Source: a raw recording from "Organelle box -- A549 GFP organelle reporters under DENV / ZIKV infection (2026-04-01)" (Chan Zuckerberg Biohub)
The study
Live A549 human lung adenocarcinoma cells, each well carrying one GFP-tagged organelle marker, were filmed in 3D on a spinning-disk confocal, uninfected or after Dengue or Zika virus was added. The collection is a set of organelle reporters under these conditions; with this marker there are 18 uninfected, 18 Dengue and 17 Zika fields, from two wells each.

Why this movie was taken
It is one uninfected control field (well A1), not chosen for what it shows, so it may be uneventful. Left: GFP-tagged SEC61B, a marker for endoplasmic reticulum. Right: label-free phase of the same field, one plane. There are only 4 frames, at 0, 6, 12 and 18 h after the first; in infected wells filming began a few hours after virus was added. Scale 0.352 µm per pixel. GFP is a maximum projection that may not span the full cell depth, shown with gamma 0.7 and fixed contrast; the brightest parts can saturate. Bleaching, drift and focus were not corrected. Cells can move, divide or detach unseen between frames. No nuclear, membrane or infection channel is shown.

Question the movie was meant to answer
Without virus, do the number, shape and position of the cells and the brightness and distribution of the ER marker change over 18 h, and if so how?

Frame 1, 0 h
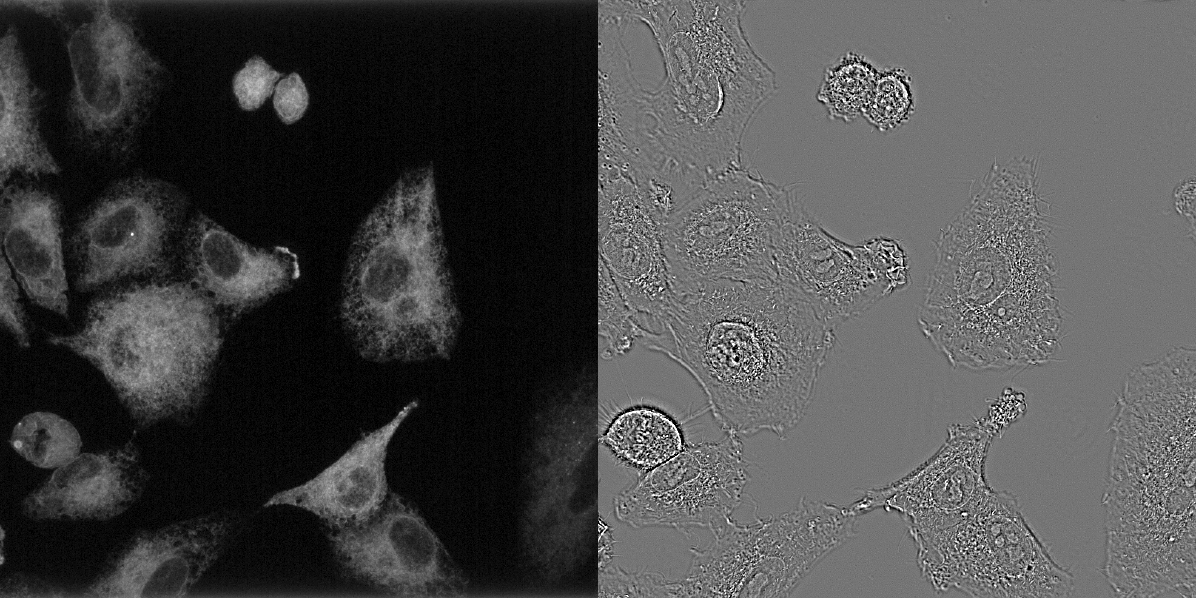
These are A549 lung adenocarcinoma cells, and GFP-SEC61B labels their endoplasmic reticulum. SEC61B is a small tail-anchored subunit of the Sec61 channel, through which ribosomes feed new secretory and membrane proteins into the ER. The ER is a single continuous membrane running from the nuclear envelope through dense perinuclear stacks to a peripheral tubule network. Dengue and Zika are known to remodel it into replication sites, so this virus-free field tests how much the ER and its cells change on their own over 18 h.

The cells are sparse, and most are well spread with an interphase ER: SEC61B outlines dark nuclei, is dense around them, and thins into a lacy mesh, clearest in the isolated cell near the centre. Reporter level varies, with the large cell at one edge very dim. A round cell at lower left, with fine fibres around it and an irregular ER-free centre, is probably in mitosis, its chromosomes excluding the ER. Two small, round, touching cells may be recent daughters or poorly attached cells; their brightness partly reflects thickness in projection. One cell carries a bright SEC61B band at its knobbly, phase-dense tip, perhaps ER crowded into a ruffling or retracting edge, though a marker aggregate is possible.

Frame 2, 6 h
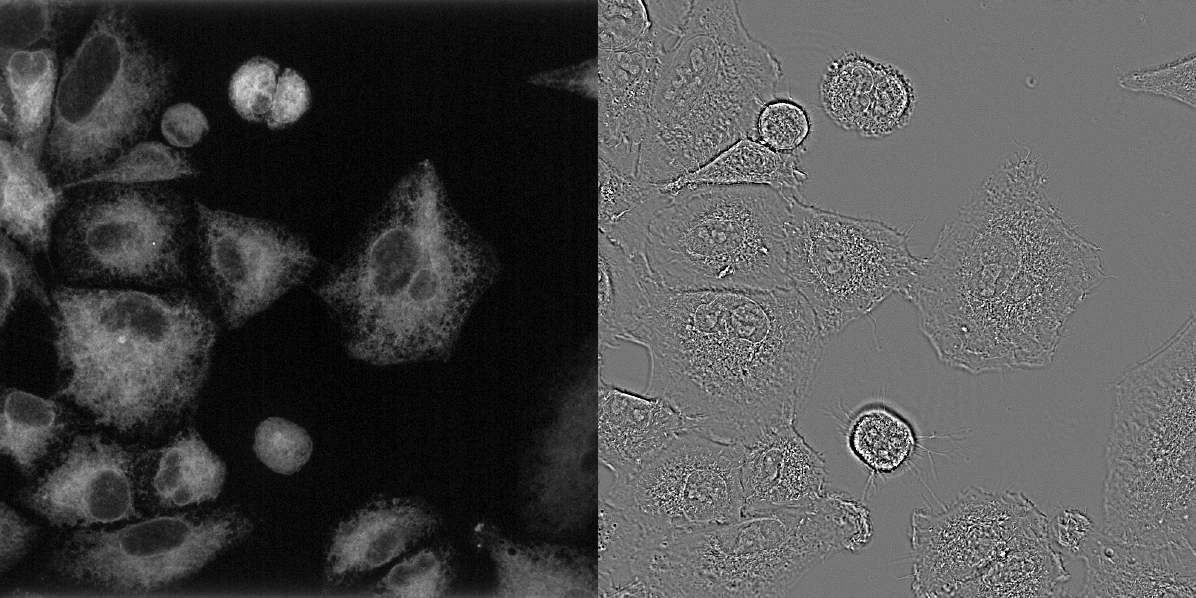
Over these six hours the uninfected cells moved, rounded and respread, while most kept an interphase ER. The cluster is more crowded, through division, migration or both; one cell is pushing a tapered process into the field from outside. The probably mitotic cell is no longer round, and spread cells now fill its place; it may have divided, but that was not caught.

Two new round cells have appeared. The smaller, about 17 µm across and touching a spindly cell beside the cluster, has an oblique ER-free band like that left by a chromosome plate, so it is probably in mitosis. The other, about 20 µm with long retraction fibres, shows no ER-free band. It sits about 30 µm from where the spindly cell of 0 h had its nucleus and may be that cell rounded up, but two spread cells near the old site leave this open.

The tip cell has lost its SEC61B band and spread a lacy ER edge toward the isolated central cell, which supports transient crowding over a lasting aggregate. The central cell's second compartment, a faint hole beside the nucleus at 0 h, is now clearly ER-rimmed, probably a micronucleus or nuclear lobe.

The touching pair covers about a third more area and is slightly brighter, but still round. Daughters usually flatten within a few hours, so poor attachment now seems likelier.

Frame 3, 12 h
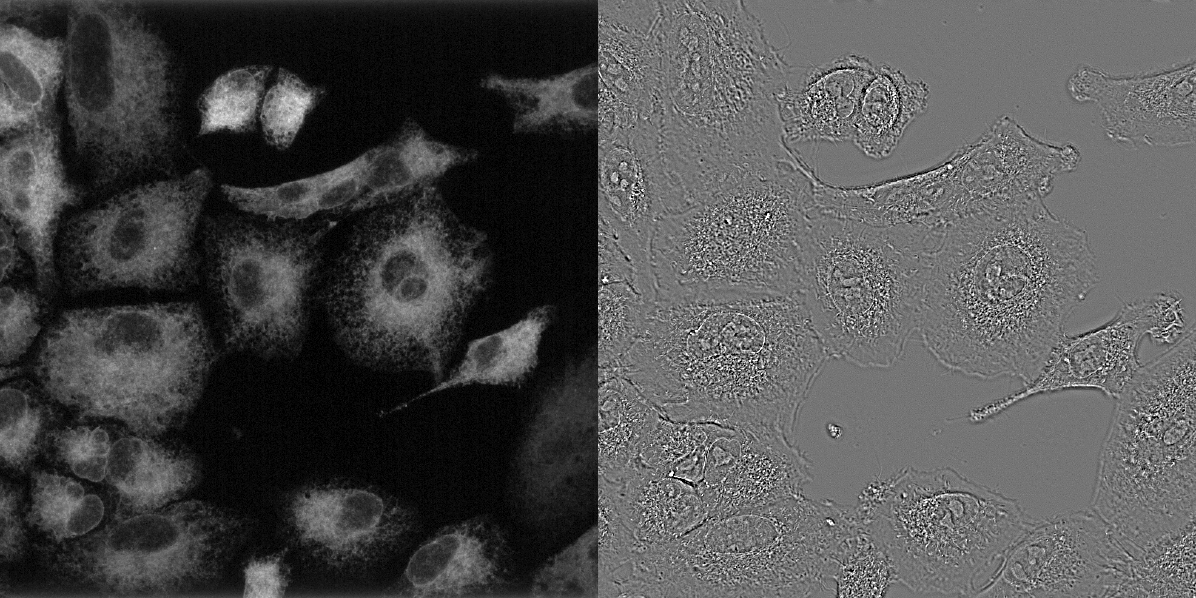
The uninfected cells keep moving and respreading, and division probably adds to their number. In the lower cluster, three small cells now stand where two stood, with their nuclei turned toward one another and dense ER on the outer sides. Two of them carry small extra ER-rimmed nuclear compartments, as sister cells from an imperfect division might, though the division was not caught. Migration adds cells too: the cell whose process had entered the field now shows its nucleus.

The touching pair has finally flattened into angular cells with meshy ER margins, so the poor attachment I favoured was at most temporary. Their mean SEC61B signal held while their footprint grew by about 40%, which points to high reporter content rather than thickness alone.

The round cell with retraction fibres is gone. A tailed cell with a ruffled front lies beyond its place, its tail pointing back that way, so it may have respread and crawled off. Only one candidate is evident, which weakens the mitosis reading for that cell without excluding it.

The smaller round cell and its spindly neighbour are gone too. A long body nearby, above the central cell, holds about three ER-free ovals and may include either of them or daughters; it is either multinucleate or overlapping cells. The central cell has become rounder, with dense perinuclear ER, an open mesh and its second compartment still against the main nucleus.

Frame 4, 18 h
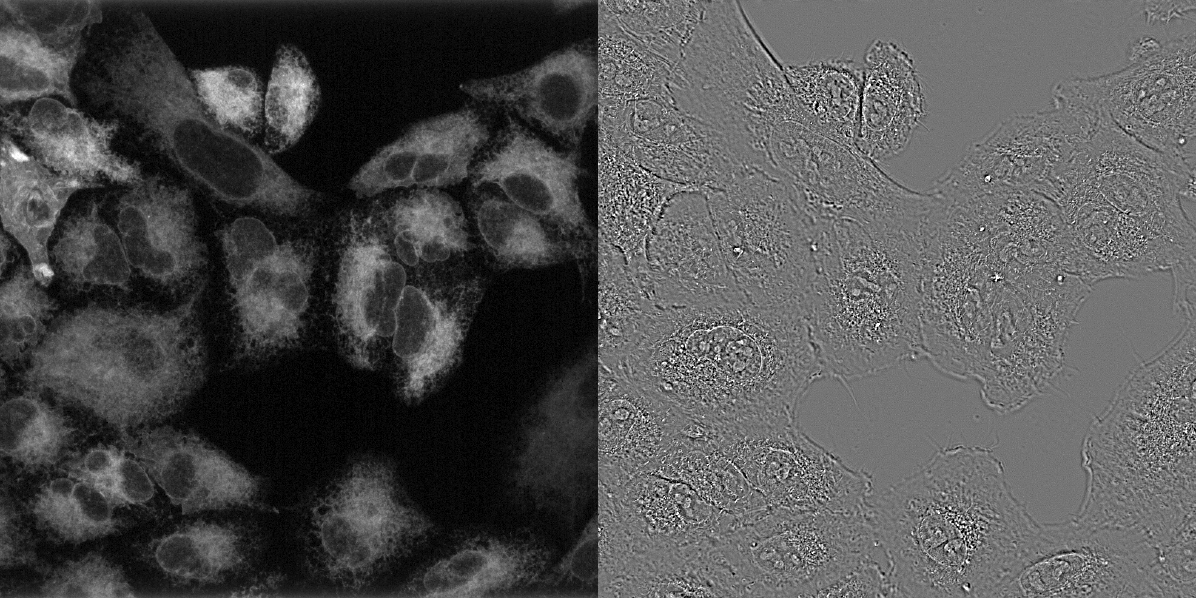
Several of these uninfected cells have probably divided between frames. The clearest case is the cell left of the central cell's neighbour: two nuclei now face each other across a thin straight boundary in phase, with dense ER on their outer flanks. A small bright SEC61B spot present in that cell since 0 h probably persists in one of the two, which favours daughters over an incoming cell. The central cell has also been replaced by a mirror pair of nuclei, but with no clear boundary between them, so binucleation stays possible. Beside this pair, a third ER mass caps a cluster of lobed, ER-rimmed nuclear compartments. A tripolar division of the already abnormal central cell is possible, but so is an ordinary division beside another cell. Between the two groups, the neighbour's single nucleus has given way to a large nucleus abutting a bilobed one, by division or overlap.

The tailed cell is gone as such; two adjoining cells nearby may include it or its daughters. The likely successor of the long cell holds two abutting nuclei, as a binucleate cell would, but the third oval is no longer in it, so overlap may have contributed.

A large-nucleus cell from the top edge, distinct from the very dim edge cell, has stretched inward, carrying its nucleus about 55 µm. Its ER is about 40% dimmer, probably spread thinner. A cell at the left edge has very bright SEC61B patches at its ends, either crowded ER or marker aggregates. Elsewhere the perinuclear-to-lacy layout persists, so crowding and rearrangement occur without virus.

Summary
SEC61B sits in the Sec61 translocon, which feeds new proteins into the ER, one membrane continuous with the nuclear envelope. Its GFP signal therefore outlines nuclei as dark ovals and shows each cell's perinuclear ER and peripheral mesh. At 0 h the uninfected A549 cells were sparse and mostly spread, with one round, probably mitotic cell. By 6 h that cell was no longer round, two other round cells had appeared, one with an ER-free band that suggests mitosis, and the edge SEC61B band had gone, its cell having spread a lacy margin. By 12 h the touching pair had flattened, a tailed cell lay near where the other round cell had been, a cell was entering from outside, and three small cells with facing nuclei stood where two had been. By 18 h closely paired nuclei with ER on their outer flanks suggested further divisions, one pair with a boundary between its cells, and one left-edge cell held very bright patches. Throughout, the ER was rearranged with each cell's shape, probably through its links to microtubules, as known from other cells [PMC8732269].

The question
Partly. Nucleus-bearing cells, counted by eye, rose from about 15 to about 29 between the first and last frames, and the area covered by SEC61B signal rose in every interval, from 32% to 56%. Both division and migration probably contributed, and one cell can be followed moving in. Shape and position changed in every interval. The perinuclear-to-lacy layout persisted in most cells, while the ER became locally crowded, cleared or one-sided. Mean SEC61B brightness within the covered area did not change measurably; in two other uninfected fields coverage also rose and mean brightness changed by 6% or less. Individual cells did vary: the large edge cell stayed dim, the touching pair brightened slightly by 6 h, one stretching cell dimmed by about 40% between 12 and 18 h, and bright patches appeared at 18 h. Cell thickness, focus, bleaching and the changing mix of cells could hide opposing trends. Six-hour gaps hide divisions and break cell identity, and three fields cannot set the normal range.

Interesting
1. The central cell, with a second nucleus-like compartment from 0 to 12 h, was replaced at 18 h by two main nuclei, a lobed cluster and three ER masses. Tripolar or faulty division of an abnormal cell is possible; in other cells, chromosomes wrapped in ER during mitosis missegregate and form micronuclei more often [PMC9066052]. Confidence is low, since a neighbour may have moved in. Filming every few minutes with DNA and membrane markers would test this.

2. ER lay mainly on the outer flanks of closely facing nuclei, in a lower cluster at 12 h and in two pairs at 18 h. This could be inherited from mitosis, when ER gathers toward the spindle poles (shown in fly neuroblasts [PMC4554919]), or reflect later centrosome positions. I am fairly confident of the layout, not the cause. Tubulin and centrosome markers in cells followed from anaphase would separate these.

3. Intense SEC61B appeared as an edge band at 0 h, gone by 6 h, and as patches in another cell at 18 h; another uninfected field of the same well also held very bright patches at 0 h. Crowded ER or stacked membranes are both possible. Weak pairing of GFP tags has been proposed to stack ER, but stacks also form with a monomeric tag on another ER protein [PMC2737311], so a monomeric tag alone would not settle it. Confidence is low. Endogenous ER staining and electron microscopy would help, and matter because such patches could be mistaken for viral remodelling.

